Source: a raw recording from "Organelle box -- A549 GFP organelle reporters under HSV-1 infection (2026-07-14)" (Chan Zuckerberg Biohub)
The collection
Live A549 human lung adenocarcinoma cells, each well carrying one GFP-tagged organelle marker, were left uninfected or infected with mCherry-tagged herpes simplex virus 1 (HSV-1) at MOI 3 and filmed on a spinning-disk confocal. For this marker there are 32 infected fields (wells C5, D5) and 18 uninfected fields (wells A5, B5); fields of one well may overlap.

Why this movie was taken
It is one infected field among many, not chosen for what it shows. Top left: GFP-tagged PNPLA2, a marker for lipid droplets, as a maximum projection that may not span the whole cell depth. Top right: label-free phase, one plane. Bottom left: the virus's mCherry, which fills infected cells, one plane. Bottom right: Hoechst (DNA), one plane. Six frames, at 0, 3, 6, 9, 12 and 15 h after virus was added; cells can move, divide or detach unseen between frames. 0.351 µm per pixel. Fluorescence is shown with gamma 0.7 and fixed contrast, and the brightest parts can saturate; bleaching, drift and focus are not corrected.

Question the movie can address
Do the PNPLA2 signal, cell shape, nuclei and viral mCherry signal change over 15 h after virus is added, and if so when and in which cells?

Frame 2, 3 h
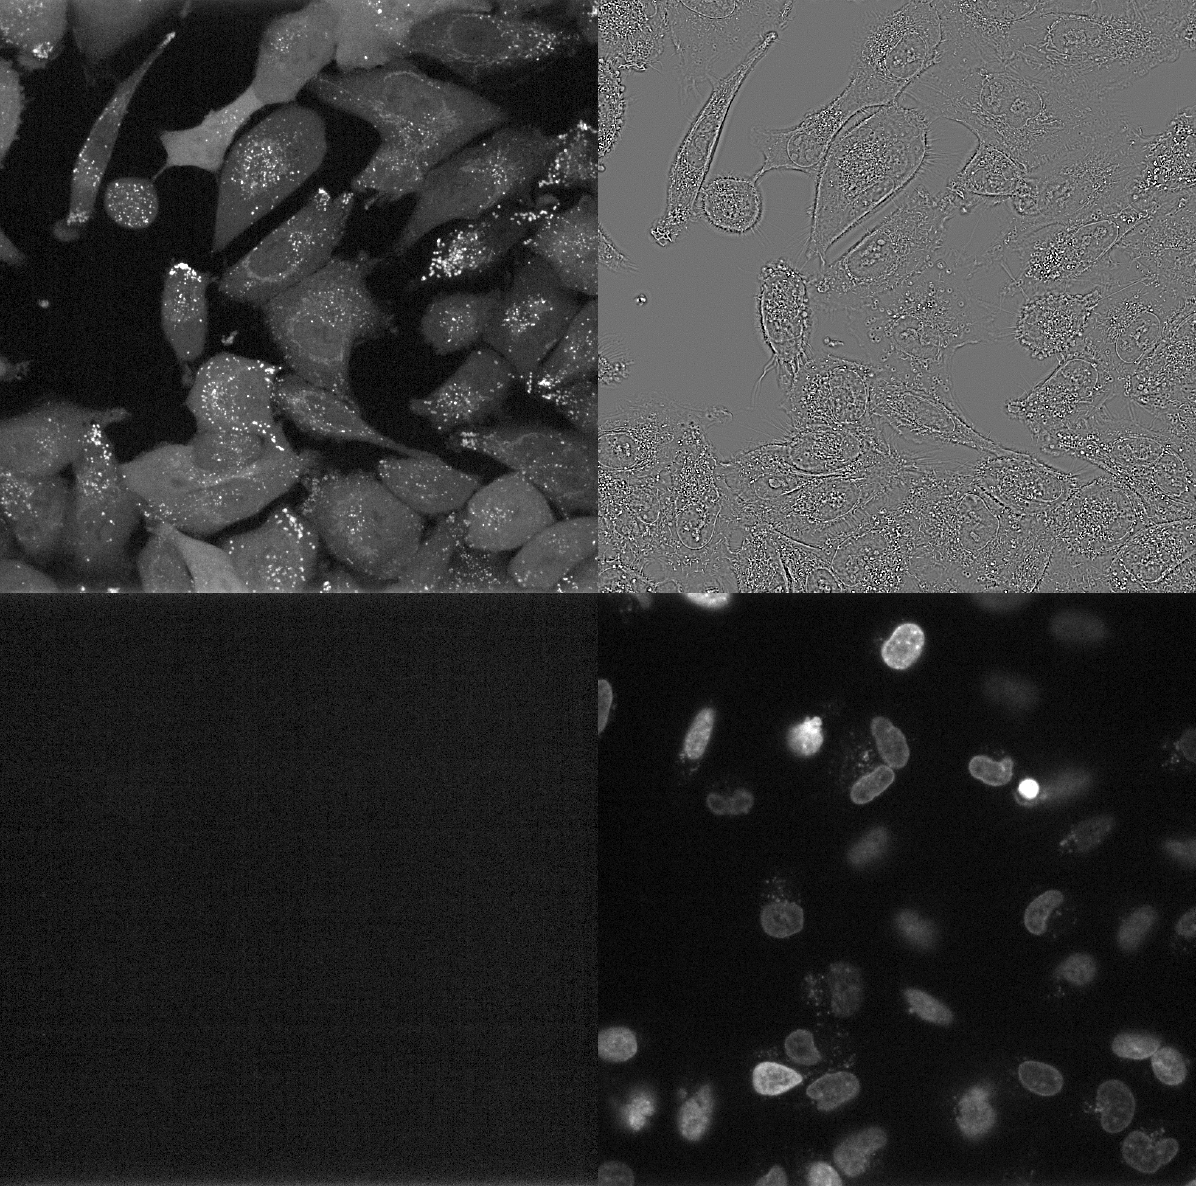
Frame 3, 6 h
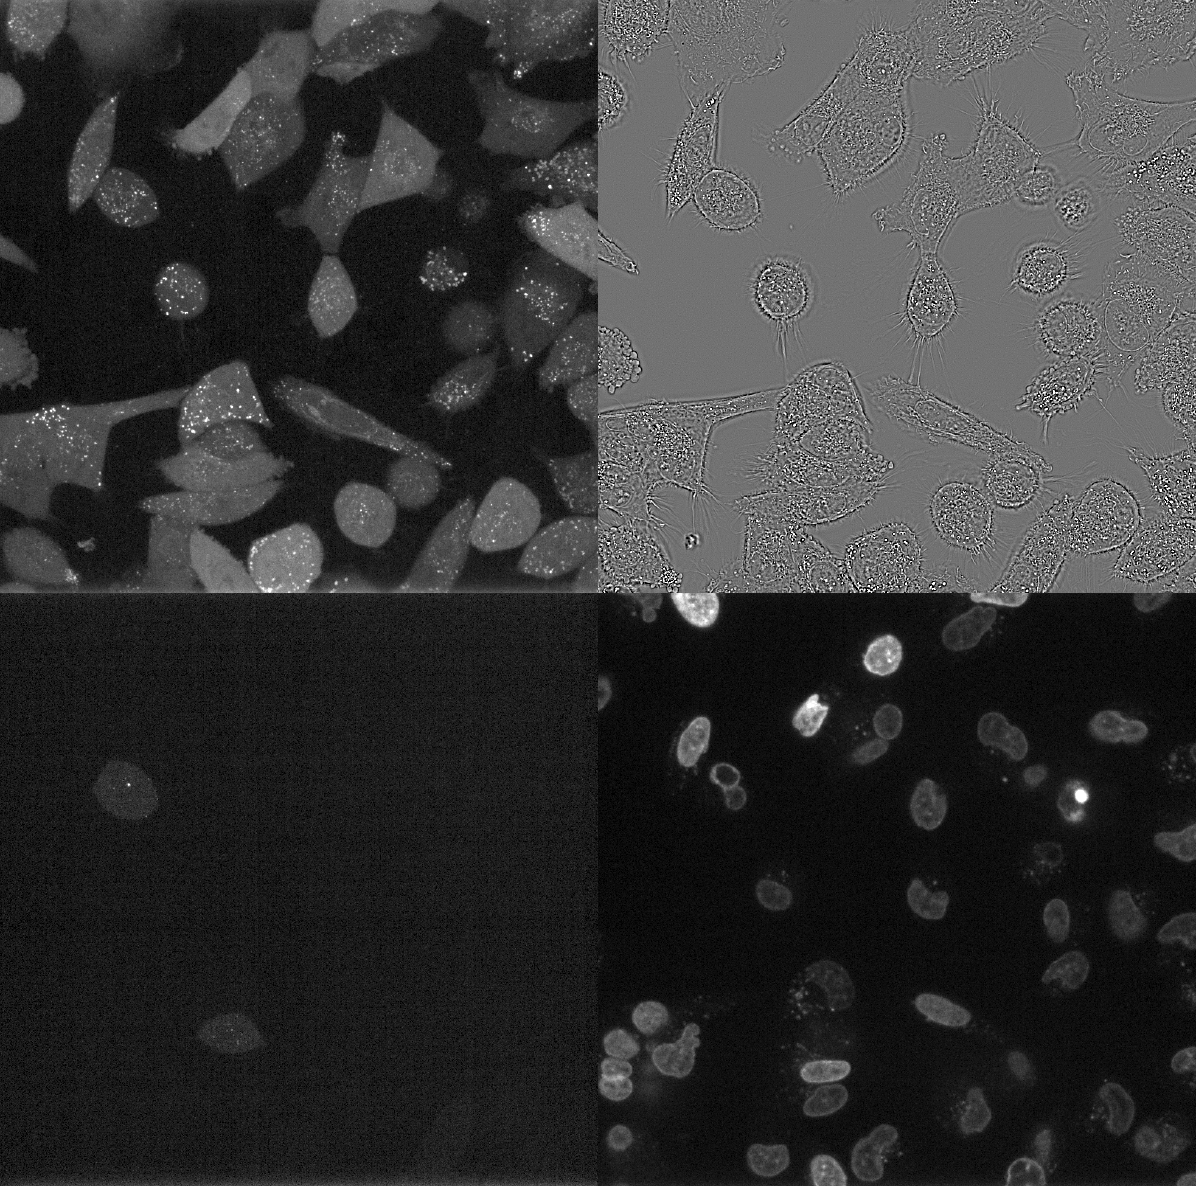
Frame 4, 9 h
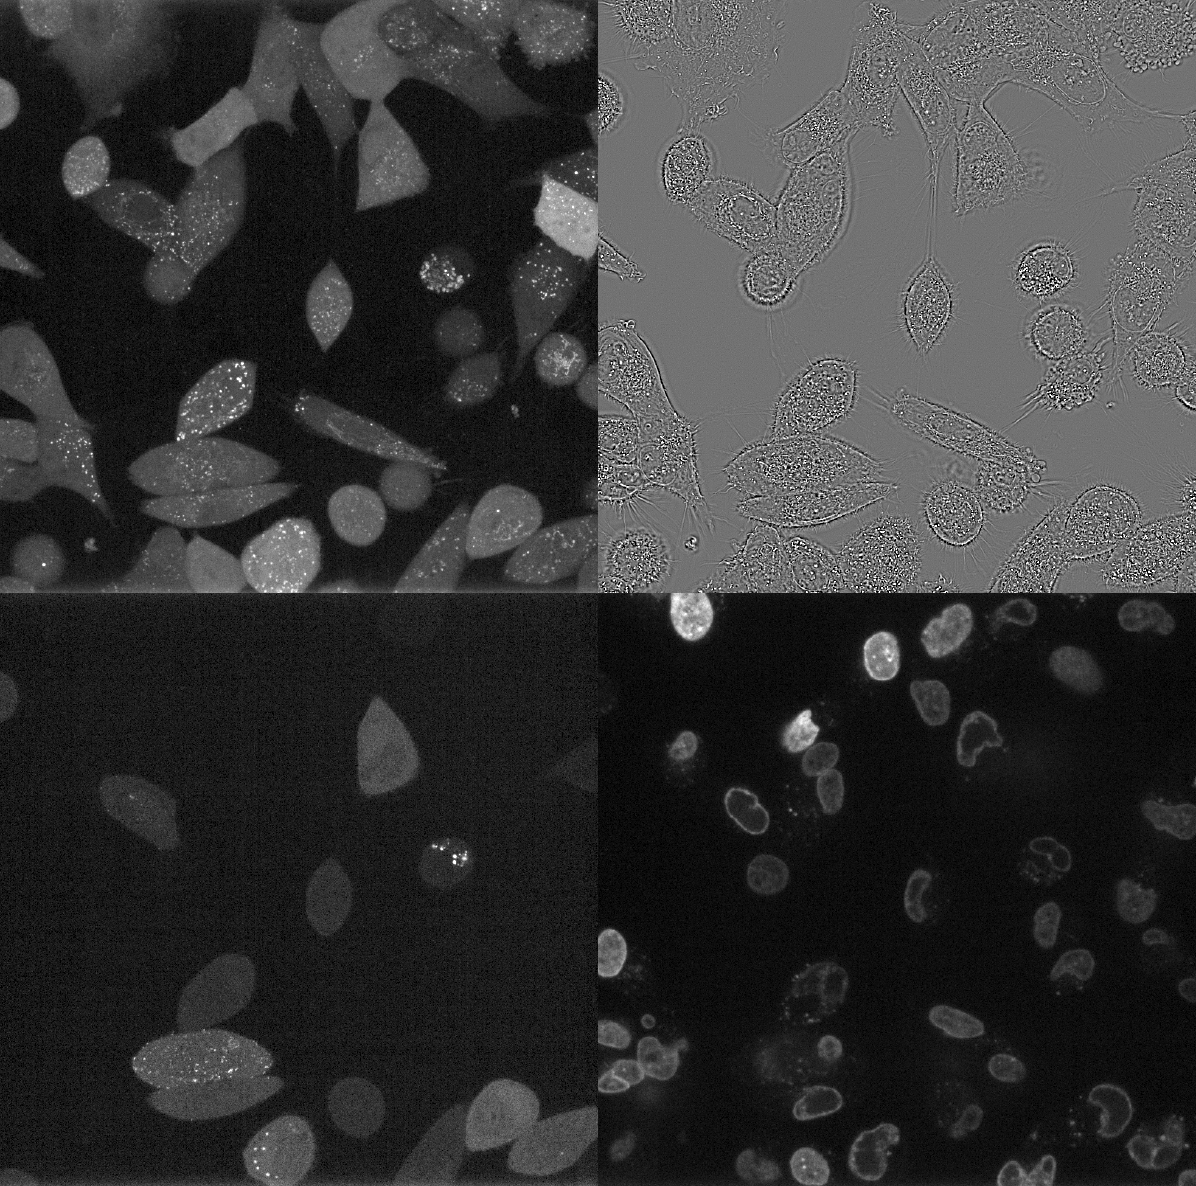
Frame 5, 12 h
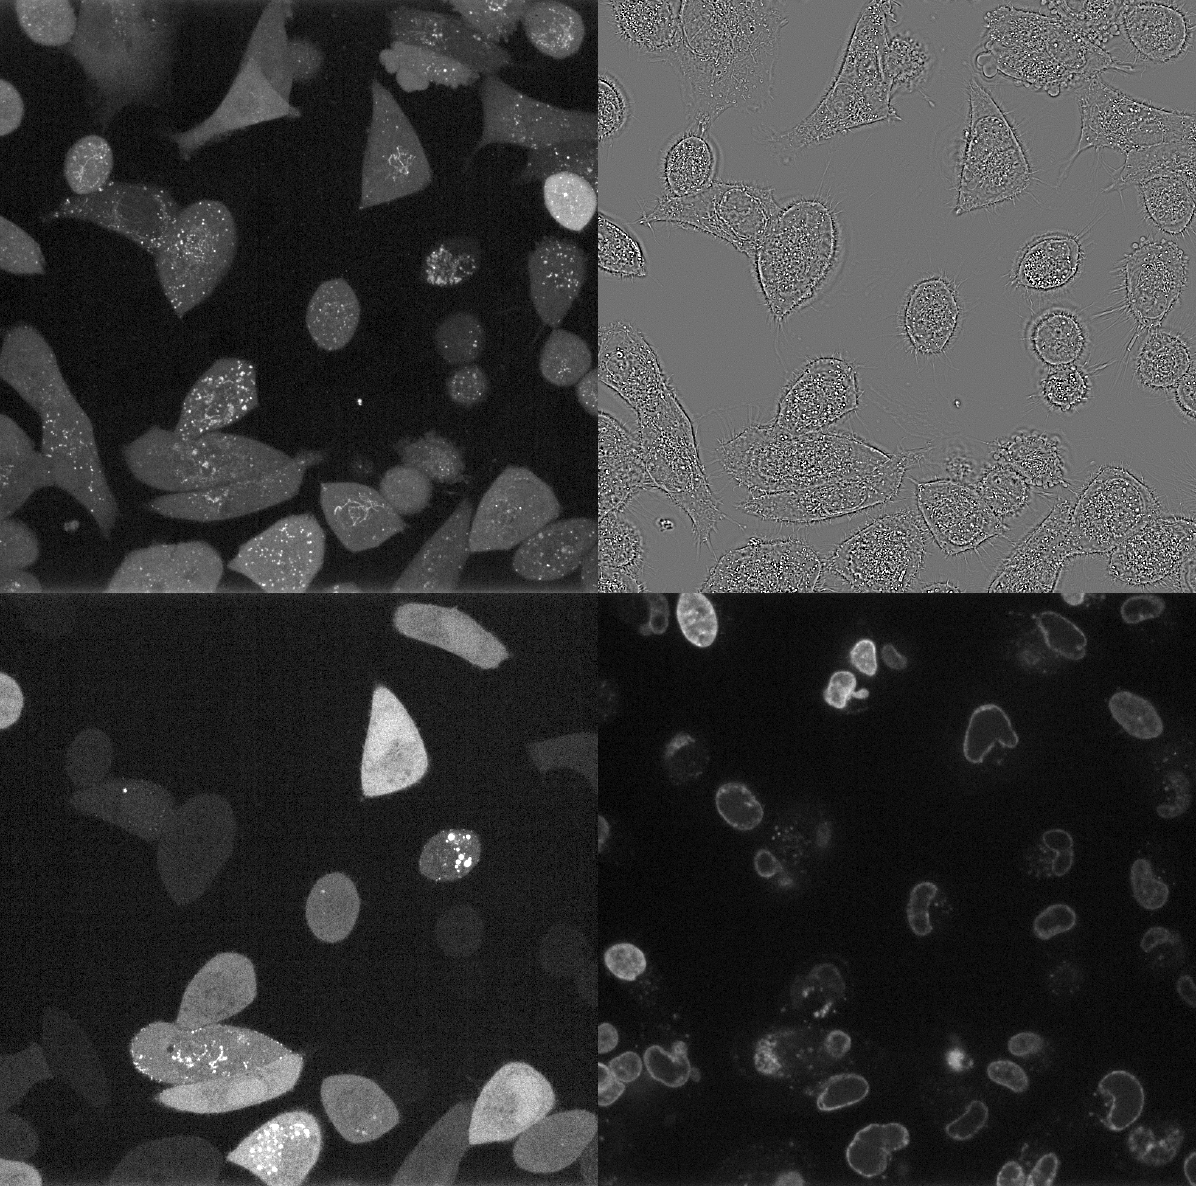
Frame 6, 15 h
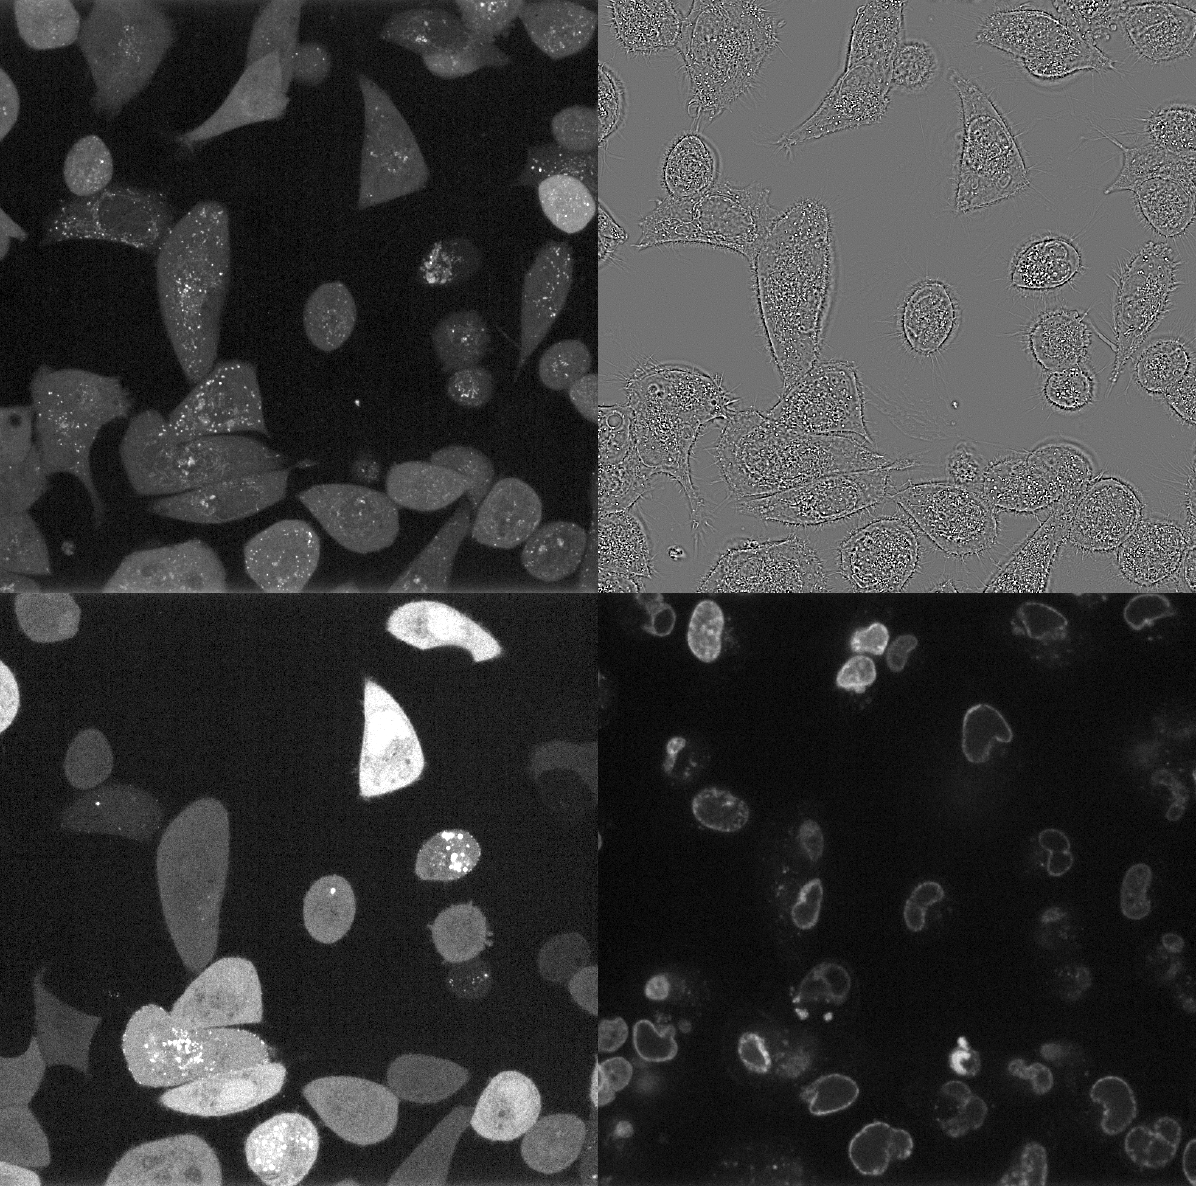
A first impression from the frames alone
PNPLA2 transiently reorganises into curved threads beside the nucleus. Seen: lipase signal forms curved threads by 9 h, most striking at 12 h, and is mostly diffuse or punctate again by 15 h in three followed cells. Reporter level in thread-bearing cells ranges from undetectable to strong. The notes record similar threads in a second infected well and only faint rims and networks in the uninfected fields checked. Known: PNPLA2 exchanges between droplets and ER or cytosol, and HSV-1 reorganises microtubules and secretory membranes. Inference: the lipase may pass through a virus-remodelled ER or Golgi domain, or lie on droplets aligned along microtubule bundles. A phase of infection not tied to reporter brightness would explain the mixed mCherry levels. A reversible lipase redistribution is not predicted by the background.

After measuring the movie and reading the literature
Fat-digesting enzyme briefly forms threads during herpes infection
In 14 followed cells from four herpes-infected fields, a tagged fat-digesting enzyme that normally sits in dots lit up as curved threads near the nucleus, usually for a single 3-hour frame, while two uninfected fields showed no such tangles but did contain one rounded cell with a short thread-like streak.

What is missing comes first. No organelle marker or z-stack was available, only two uninfected fields were seen, and one rounded uninfected cell shows a short thread-like streak at 15-18 h. Infection as the direct cause, and the nature of the threads, are therefore untested.

PNPLA2 (adipose triglyceride lipase) starts the breakdown of stored fat and normally appears as dots over a diffuse pool. In the main field, three cells are dotted or diffuse at 9 h, carry branched threads at 12 h and have lost them by 15 h; a fourth has them at 9 h. All three other infected fields opened, across both wells, repeat it. Of 14 followed cells, 10 have threads in one frame and not the next, 2 in two frames, and 2 peak in the last frame; 12 of 12 with a later frame lost them, 3 into bright clumps. These cells were chosen for having threads, so the count describes duration, not frequency.

In shuffled patches, clear threads occur in 15/48 infected patches at 9-15 h, 0/48 infected at 0-6 h and 0/48 uninfected. A further 96 uninfected patches at 9-18 h, not blind, gave no tangles. But the ranker missed the uninfected streak, and one infected cell already has threads at 6 h. Automatic whole-field measures did not separate the groups.

Bleed-through and saturation are unlikely. Projection could join closely spaced droplets, but threads branch and coexist with separate droplets. Rounding cannot be excluded, though cells already rounded in the previous frame lack threads and some thread cells are spread.

Reporter brightness in thread cells runs from background to strong. Threads lie within 3 h of first visible mCherry in 13 of 14, no closer than shuffled pairs (p=0.47), so a fixed infection phase is unproven.

The best reading, an inference, is transient relocation onto a membrane organelle. Mitochondria become elongated and branched in HSV-1 infection. The ER/ERGIC route is where PNPLA2 accumulates when delivery to droplets is blocked. Neither explains disappearance within 3 h; local GFP also rose in 3 cells, against pure redistribution, and phase coincidence is mixed. Droplets on bundled microtubules remain a rival.

The record has no paper and no such phenotype. The nearest opened paper, PMC9262197, shows branched mitochondria and transiently larger droplets; the lipase threads followed in single living cells are what is new. Ten searches found no report of them. Mitochondrial, ER/ERGIC and lipid markers, the archive's z-stacks and all 18 uninfected fields would decide.

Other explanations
1. Rounding, stress or projection rather than infection itself (about 12%). For: a rounded uninfected cell has a short streak at 15-18 h; infected cells are retracted; GFP is a maximum projection; faint perinuclear networks exist in uninfected cells. Against: cells already rounded or retracted in the previous frame lack threads, and some thread cells are spread (C5_4 a, C5_4 d). No set of rounded uninfected cells to count, so this is not excluded.

2. Droplets in tight rows on virus-bundled microtubules (about 12%). For: bundles form around the juxtanuclear region. Against: branched continuous threads coexist with separate droplets and survive a 3.9 µm line opening. Not excluded at 0.35 µm per pixel in projection.

3. PNPLA2 on cytoskeletal filaments or as a polymer (about 9%). For: long thin loops across the nucleus in C5_4 at 9 h. Against: no report found; branching.

4. Bleed-through, saturation, fold or debris (about 2%). Against: channel comparison and position inside cells.

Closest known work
NEAREST: PMC9262197 (opened, passages), cryo-soft-X-ray tomography of HSV-1 cells: mitochondria elongate and branch, sometimes into one network; lipid droplets transiently enlarge. Same: virus, branched organelle, transient droplet change. New here: a droplet lipase seen in threads, and the same living cell followed before, during and after.

PMC11045090 (opened, passages): thin, elongated perinuclear mitochondria and more ER-mitochondria contacts in HSV-1. Same: place, timing. Differs: no lipase in passages read.

PMC7948757 (opened, passages): staged HSV-1 reporter; microtubule bundling, and organelles gathering around the juxtanuclear compartment. Differs: other markers.

PMC3138737 (opened, passages): PNPLA2/ATGL binds GBF1 and accumulates on ER/exit sites when delivery to droplets is blocked. Differs: no virus, no transient threads.

PMC3669214 (opened, keyword passages): GFP-PNPLA2 droplet targeting; nothing relevant on threads found.

PMC7316345 (abstract only): ATGL in hepatitis C assembly. PMC8280141 (abstract only): transient early droplet rise after viral infection.

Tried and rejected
Whole-field ridge and line-opening measures: dominated by cell edges, droplets and density, do not separate infected from uninfected. First shuffled sheet: wasted on the bright border, repeated. Alignment to mCherry onset: not supported (p=0.47). Phase coincidence: z 2.2-3.1 in 5 of 14 cells, weaker or absent in 9, too mixed for organelle identity. Uninfected late patches: no clear tangles but ranker sensitivity is imperfect. Could not be run: organelle markers, z-stacks, reporter-negative bystander control, the other four listed uninfected movies (limit of 5 reached).

